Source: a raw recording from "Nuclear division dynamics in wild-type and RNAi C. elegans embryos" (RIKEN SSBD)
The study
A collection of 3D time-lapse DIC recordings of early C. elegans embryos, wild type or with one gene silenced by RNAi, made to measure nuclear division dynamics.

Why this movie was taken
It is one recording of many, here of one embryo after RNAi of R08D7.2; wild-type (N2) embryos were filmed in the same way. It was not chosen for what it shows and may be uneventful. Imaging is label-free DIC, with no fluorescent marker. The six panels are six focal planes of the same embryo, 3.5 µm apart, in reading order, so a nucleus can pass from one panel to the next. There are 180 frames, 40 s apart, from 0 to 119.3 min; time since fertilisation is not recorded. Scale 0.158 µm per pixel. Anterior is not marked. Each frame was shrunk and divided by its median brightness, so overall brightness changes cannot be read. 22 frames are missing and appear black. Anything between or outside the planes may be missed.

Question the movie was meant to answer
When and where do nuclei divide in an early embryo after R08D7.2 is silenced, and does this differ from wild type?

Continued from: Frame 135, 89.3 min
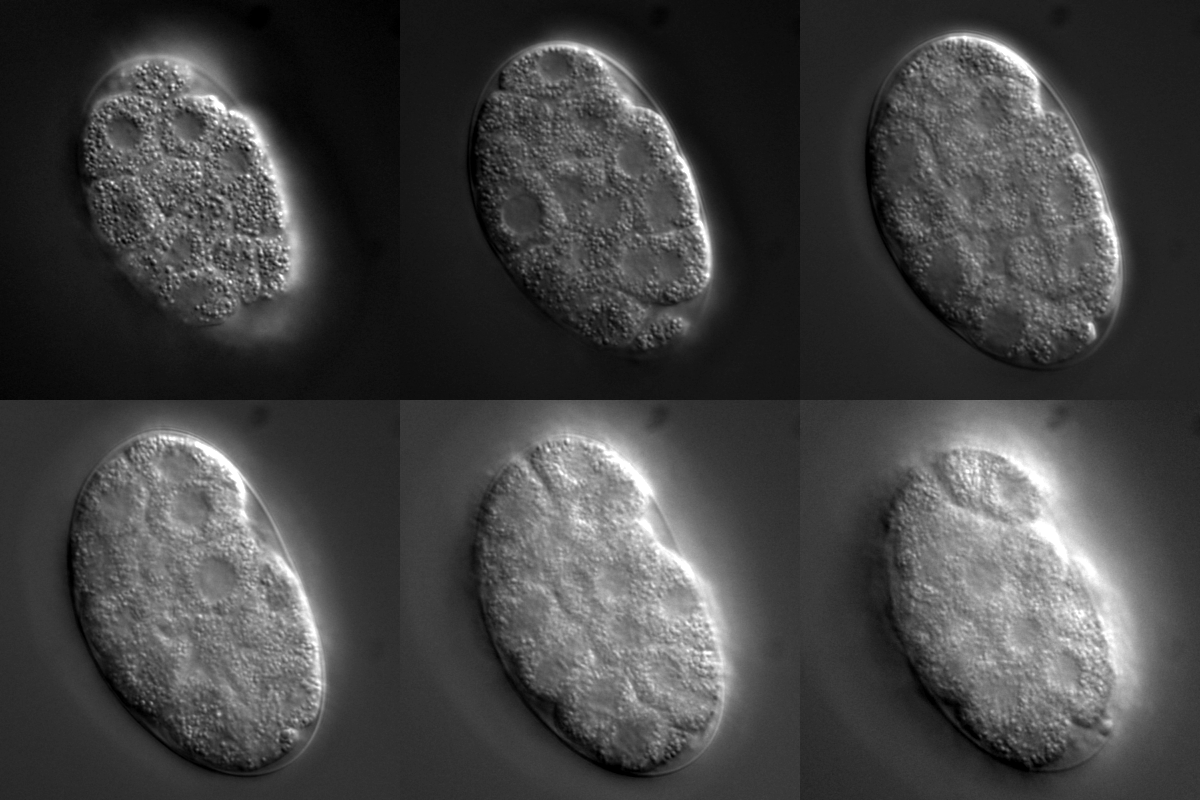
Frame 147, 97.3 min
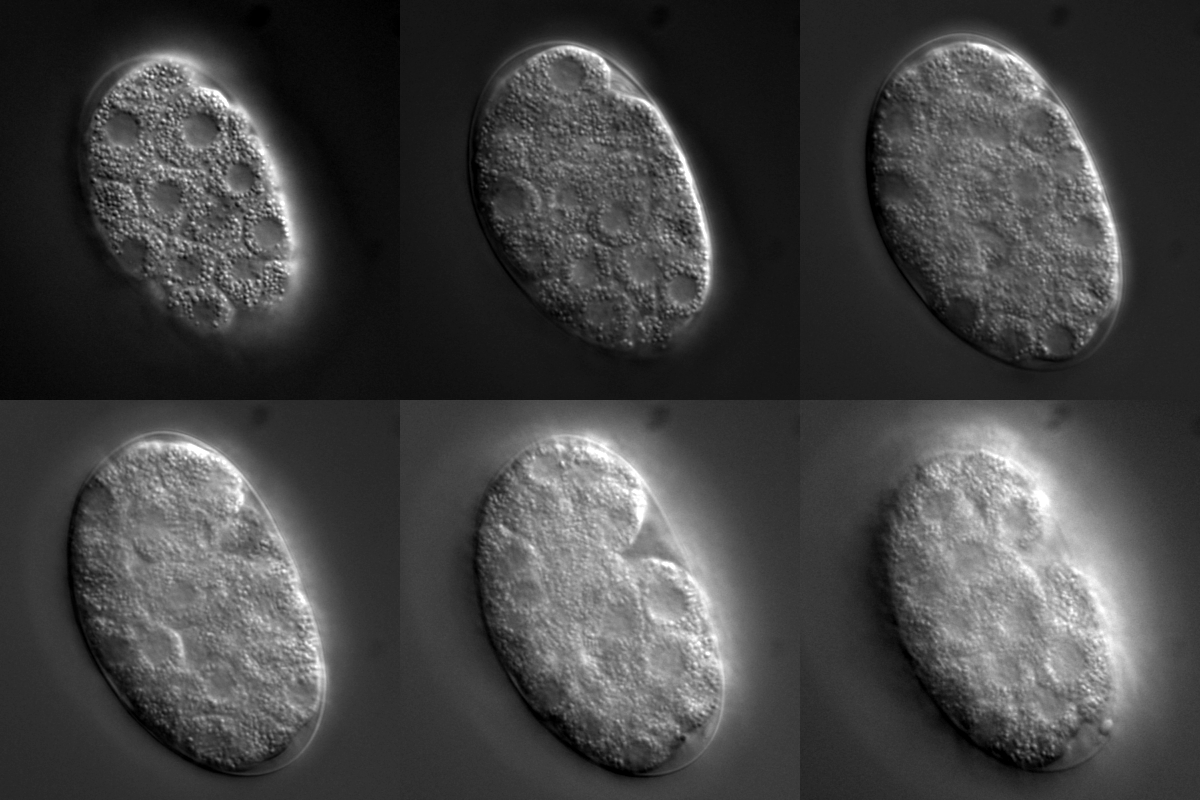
The anterior and surface AB cells finish this mitotic round, and the internalised gut precursors divide. Surface cytoplasm lacks crisp nuclei near 90.6 min, small clear areas reappear by about 93 min, and by 97.3 min round nuclei fill most of the shallowest plane. This places the wave about 25 min after the 64 min one. Two nuclear areas deep at the posterior fit completed division of the cell with the streaky spindle.

Ea and Ep reach 14–15 µm from the embryo's outline by 94 min. Ea's large nucleus is then lost and two smaller ones lie on either side of its position by 97.3 min. Ep's stays large until 94.7 min, is stretched at 96.0–96.7 min and has also given two by 97.3 min. About 40 min after E cleaved, this matches the wild-type Ea and Ep cycle of 40–42 min [PMC4152275]. Division following the inward movement, with other nuclei now lying ventral to them, supports gastrulation.

A large posterior nucleus in the fourth plane, probably D's, disappears between 96.7 and 97.3 min, through mitotic entry or movement in depth.

The ventral posterior cleft opens from 92 min and is deepest now. Ingression and repacking could leave such a gap; the cell anterior to it keeps an intact nucleus, so mitosis alone does not explain it.

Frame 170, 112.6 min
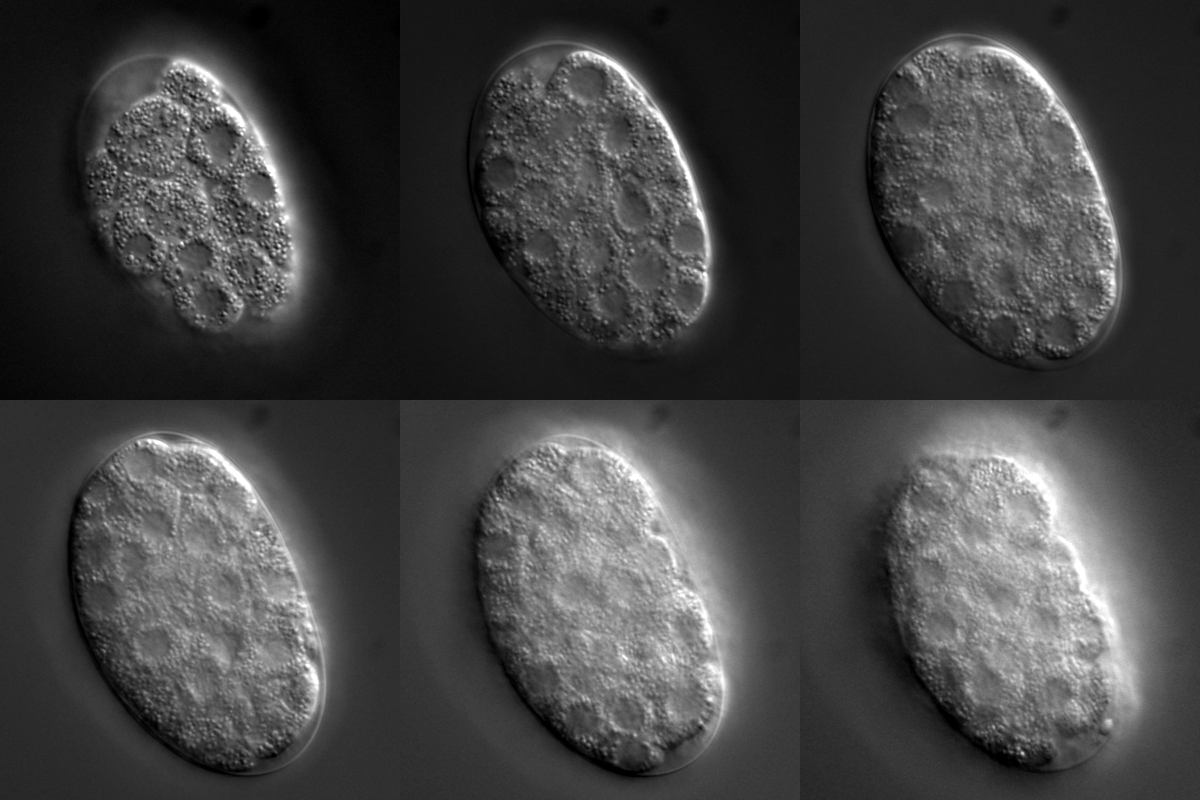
The embryo spends most of this interval in interphase, and its leading surface cells begin another mitotic round near the end. Nuclei stay crisp at nearly every depth through about 105 min, and several in the second plane become large by 110.0–112.6 min, fitting growth before division. The large dorsal posterior surface cell keeps a clear nucleus until about 110–111 min, but by 112.6 min it is rounded and granular with none visible, suggesting envelope breakdown; a neighbour's nucleus is lost over the same minutes, though another nucleus lies just beneath. By position these are probably granddaughters of C, entering mitosis about 30 min after their mothers. A surface AB nucleus also fades, roughly 22–25 min after the last AB wave, so that cycle remains long.

The deep ventral posterior cleft mostly closes between 97.3 and 105 min, arguing against lasting adhesion failure. Shallow posterior nuclei drift about 3–5 µm toward the ventral side while several anterior ones barely move, so the posterior surface shifts or twists rather than the whole embryo rolling rigidly, and a gap opens beneath the eggshell on the opposite, dorsal side. Cells moving to cover the internalised gut precursors could produce such a shift, but repacking after division could too.

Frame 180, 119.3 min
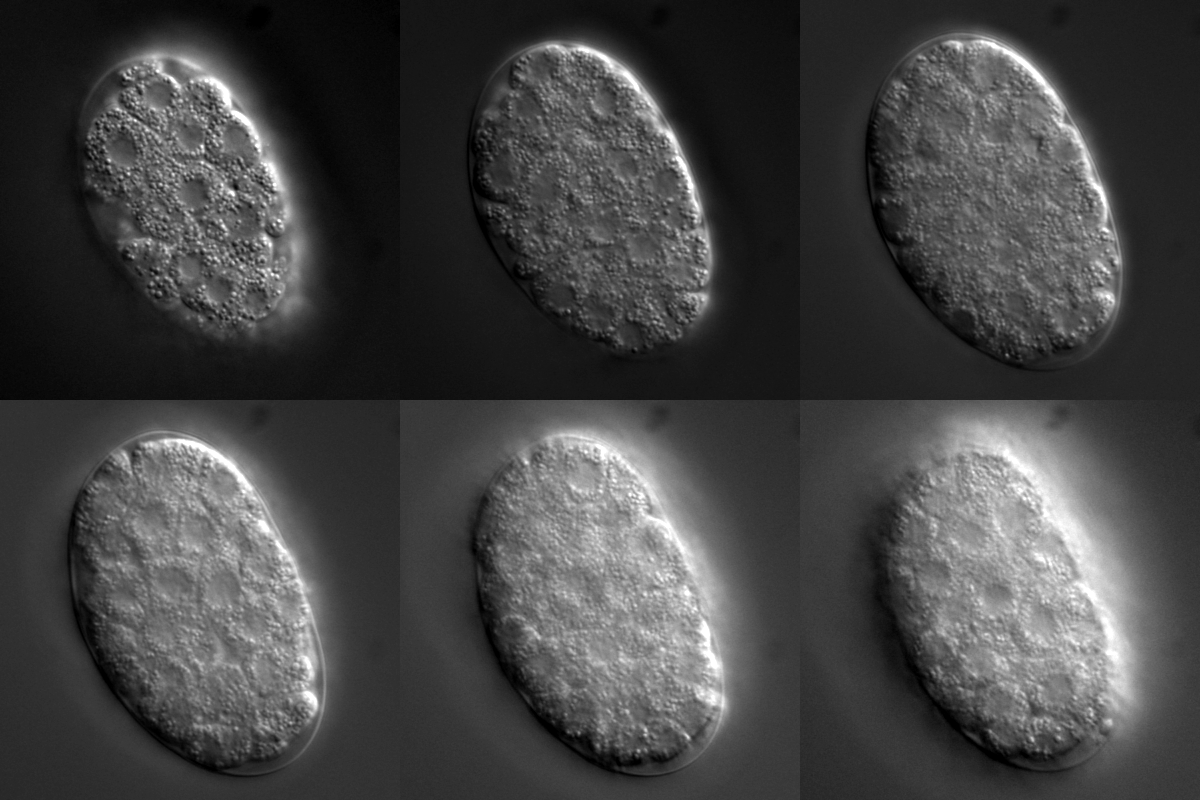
The surface cells pass through mitosis in a staggered wave and are largely back in interphase as the recording ends. The dorsal posterior cell that had lost its nucleus shows a rounded clear one in its place by 114.6 min, and its rounded neighbour also gains one, so both probably divided just before. Anterior nuclei follow: those in the shallowest plane stay round until about 114 min, are lost by 116.0 min as their cells change shape, and are replaced by several smaller nuclei by 119.3 min. The nucleus at the posterior tip in the second plane also disappears between 114.6 and 116.0 min. This places the AB wave about 25 min after the previous one, so the cycle remains long.

Deep nuclei, including two side by side in the fourth plane, persist through the wave. They lie close to where the daughters of Ea and Ep formed at 97 min, so they are probably gut precursors, which cycle slowly in wild type. The posterior gap fills as cells spread and repack.

Overall, division order, lineage-specific cycle lengths and inward movement of the gut precursors resemble wild type, but one embryo cannot exclude subtle effects.

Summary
The embryo divides without growing, using maternally supplied asymmetry to give its lineages different clocks. The paired pronuclei lost their envelopes by 3.3 min, and an unequal cleavage near 5–7 min gave a larger AB and a smaller P1. AB cleaved at 19 min and P1 about 2 min later. ABa and ABp divided near 32 min, EMS at about 36–37 and P2 at 39–41, giving eight cells. Further AB waves came near 48, 64, 89 and 115 min, so the AB cycle went from about 14–16 to about 25 min. MS cleaved near 54 min, E at 55, C at 59 and P3 at 64–65. The E daughters then moved inward and divided at 94–97 min. The embryo ended as many small cells, mostly in interphase.

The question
Largely, up to about 24 cells. The order AB, P1, then ABa with ABp, EMS, P2, and later AB, MS, E, C, P3, is the wild-type order, and cell sizes and positions fit it. From birth to cleavage, AB cells took about 16 min, MS 17, E 18–19, C 19 and P3 25. The MS daughters took about 22 min and the E daughters about 40, close to the published 22–24 and 40–42 min [PMC4152275]. After 70 min most AB cells cannot be named individually.

No difference from wild type is established. From nuclear fading in AB to fading in its daughters took about 14–15 min here, about 17 in the other R08D7.2 recording and roughly 13–15 in four wild-type recordings. Those values are automated and approximate, cell identities in the other movies were not checked by eye, and temperature and knockdown are unknown. A modest slowing, or ineffective RNAi, cannot be excluded.

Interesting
1. Each founder lineage keeps its own clock: at 48 min all four AB cells divide while MS, E, C and P3 hold crisp nuclei. Confidence is high for the early cells. PLK-1, CHK-1 and cell size could set the delays; histone–GFP lineage tracing with each perturbed would test this.

2. The E daughters' nuclei move from about 8–9 µm to 14–15 µm from the embryo's outline between 70 and 94 min, before dividing. This is probably gastrulation, with moderate to high confidence. The clefts that open and close nearby could reflect ingression, repacking or mitotic tension. Membrane, HMR-1 and myosin markers would separate them.

3. The AB daughters tilt at 32 min, and the embryo rolls from 40 to 46 min, then partly back. Chiral actomyosin flows drive such a skew in wild type [PMC7394549]; the roll could reflect compression and unequal cell pushing. The tilt is fairly secure, but its handedness depends on plane order. Myosin imaging in compressed and uncompressed embryos would test the causes.

